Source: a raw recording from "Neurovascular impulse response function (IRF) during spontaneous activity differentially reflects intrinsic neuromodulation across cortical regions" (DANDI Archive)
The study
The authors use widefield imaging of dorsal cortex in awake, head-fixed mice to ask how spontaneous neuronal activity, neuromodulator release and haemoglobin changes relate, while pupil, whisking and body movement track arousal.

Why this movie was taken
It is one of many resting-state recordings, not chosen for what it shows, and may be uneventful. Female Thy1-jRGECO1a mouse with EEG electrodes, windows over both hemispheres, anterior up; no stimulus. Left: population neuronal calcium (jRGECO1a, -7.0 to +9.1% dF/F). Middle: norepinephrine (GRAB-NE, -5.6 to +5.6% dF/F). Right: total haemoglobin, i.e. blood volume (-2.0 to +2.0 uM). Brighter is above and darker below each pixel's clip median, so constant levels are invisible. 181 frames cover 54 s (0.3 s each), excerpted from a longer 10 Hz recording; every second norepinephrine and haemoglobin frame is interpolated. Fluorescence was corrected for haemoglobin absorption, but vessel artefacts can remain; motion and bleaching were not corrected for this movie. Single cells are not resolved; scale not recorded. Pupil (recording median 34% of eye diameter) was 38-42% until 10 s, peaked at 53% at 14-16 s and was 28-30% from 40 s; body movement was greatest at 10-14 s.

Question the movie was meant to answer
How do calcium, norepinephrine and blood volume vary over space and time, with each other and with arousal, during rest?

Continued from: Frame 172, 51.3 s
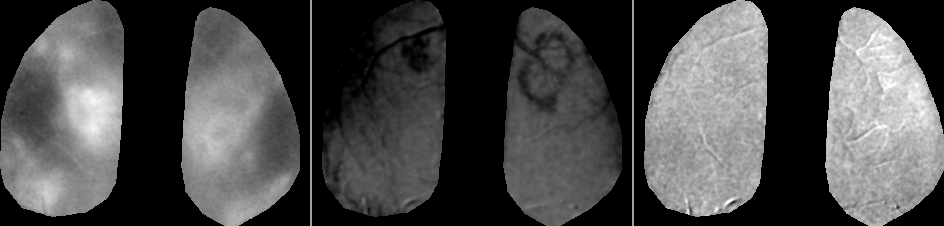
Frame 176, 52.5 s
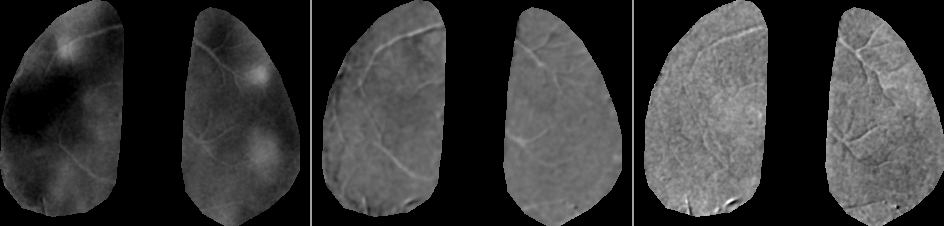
Cortical neurons slide into a deep quiet that covers nearly the whole cortex and is deepest in left lateral populations. The left central-medial burst weakens by 51.6 s as activity shifts toward right anterolateral cortex. At 52.2 s paired anterolateral foci fire with a small left posterior focus. By 52.5 s mean calcium is nearly 4% below median and 99% of cortex is low; the shrinking anterolateral pair stays only about 1% above median, and a right posterolateral patch merely stands out from its surroundings. Left lateral cortex partly recovers at 51.9 s, then drops to about 7% below median without another strong burst there. Post-burst silence, my 51.3 s suggestion, therefore does not explain this second drop; because the fall is so widely shared, withdrawn thalamic or arousal drive fits better.

GRAB-NE is lowest at 51.6 s and is recovering at 52.5 s, still about 1% below median, and the rings fade with it, as fixed sensor differences predict. Blood volume falls over the same period, so absorption error again competes with renewed constriction. A faint left central-medial patch keeps more blood than its surroundings at 52.2 to 52.5 s, about a second after the burst there. Delayed arteriolar dilation is possible, but the contrast is weak.

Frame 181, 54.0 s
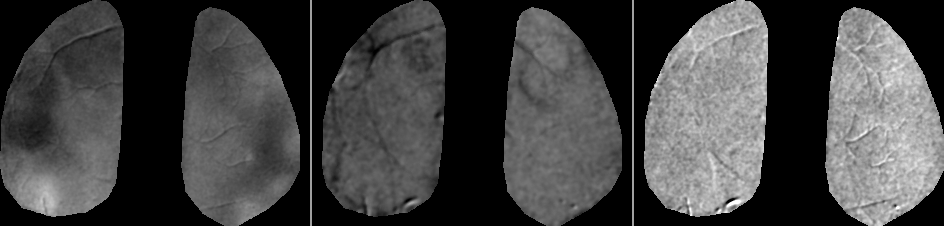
Cortical neurons reach their deepest shared quiet of the whole recording at 52.8 s, about 5% below median, and then recover. Left lateral neurons climb first, from about 7% to 2% below median within 0.3 s, with a band that just reaches median while the rest of the cortex is still falling. Such early recovery fits rebound from a brief silent phase, whereas the cortex-wide trough points to drive lost by all regions together. Anterior populations lead on both sides at 53.1 s, with weaker posterior ones, while medial cortex is low. Activity then returns in left central-to-posterior and right posterior cortex, and medial cortex on both sides is back slightly above median by 53.7 s as left lateral cortex falls again. By 54.0 s a left posterior focus remains. The bilateral recovery again suggests shared thalamic or callosal drive.

GRAB-NE falls from near median at 52.8 s to a low at 54.0 s as blood volume rises across both hemispheres. Easing constriction is possible, but the opposition and paired vessel edges keep absorption error and motion in play. The anterior-medial patches darken again in the same places, as fixed sensor differences predict. The faint left central-medial blood patch is lost in this broad rise, so local arteriolar dilation there remains unproven.

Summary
Spontaneous cortical firing, norepinephrine and vascular tone interact in this resting mouse. Pyramidal populations fire in sub-second bursts, often mirrored between hemispheres, probably through callosal or shared thalamic drive. These ride on slower changes: during movement, mean calcium stayed about 3 to 5% above median (11-14 s), ending in a bilateral burst at 14.1 s. The norepinephrine signal climbed alongside and peaked at 16.8 s, two to three seconds after that burst and just after the pupil peak, as locus coeruleus release predicts. From about 31 s, as the pupil shrank, regional bursts became stronger and troughs deeper, and lateral, medial and anterior populations swapped activity within 0.3-0.9 s. Calcium was lowest across the whole cortex at 52.8 s.

GRAB-NE was mostly low from 42 s, while blood volume was often high. Declining release and eased constriction fit, but uncorrected bleaching and absorption error could contribute. Whole-hemisphere blood-volume swings opposed GRAB-NE. Beneath them, arterioles probably dilated locally about a second after neurons fired, throughout the recording and most visibly at 15.0, 28.8, 32.4-36.0 and 42.6 s.

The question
The movie answers partly. Calcium varies fastest and most locally, often bilaterally (14.1 and 43.5 s). Norepinephrine is broader, lags the slow calcium changes by about two seconds, rises near pupil dilation (14.4-16.8 s) and is mostly lower when the pupil is small, but shorter swings do not track the pupil. Blood volume has two parts. With each hemisphere's average removed, local blood volume follows local calcium by 0.6-1.2 s (correlation about 0.5, against about 0.1 by chance), equally in both hemispheres and in all thirds of the movie; another recording of this mouse shows the same. The hemisphere averages instead oppose GRAB-NE (correlation -0.7) without a lag at 0.6 s sampling. Constriction could explain that opposition, as could absorption error, motion or pulsation; locus coeruleus activation has been reported both to lower and to raise flow (PMC12516802). One arousal episode, interpolated frames and uncorrected bleaching prevent firm conclusions about norepinephrine's causal role.

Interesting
1. Lateral, medial and anterior populations take turns standing out from the rest (42.9-43.5 and 47.4-51.3 s), but in absolute terms lateral and medial calcium rise and fall weakly together, and the exchange has no fixed period. Linked networks, inhibition or travelling waves could produce it. I am confident of the fast regional exchange, not of true antagonism. Full-rate lag analysis with EEG, then silencing thalamic or callosal input, would test this.

2. An anterior-medial patch on the left and rings on the right amplify every GRAB-NE rise and fall about 1.6-fold, without extra blood-volume change, and the right rings recur in another recording of this mouse. Sensor expression around injection sites is likeliest. Absorption error should scale all fluorescence equally, so this amplification suggests that part of even the fast swings is real sensor signal. Confidence is moderate. Baseline fluorescence maps, histology and a norepinephrine-insensitive sensor in this mouse would test it.

3. Locally, GRAB-NE falls about a second after neurons fire, together with or just after the local filling. Norepinephrine is therefore unlikely to drive that filling; residual blood absorption is the simpler reading. A mutant-sensor control in another mouse also carries a local blood-linked signal, of opposite sign, so correction errors seem to differ between animals. Confidence is low to moderate. Burst-triggered averages with motion correction, plus arteriole-diameter imaging during adrenergic blockade, would separate these effects.

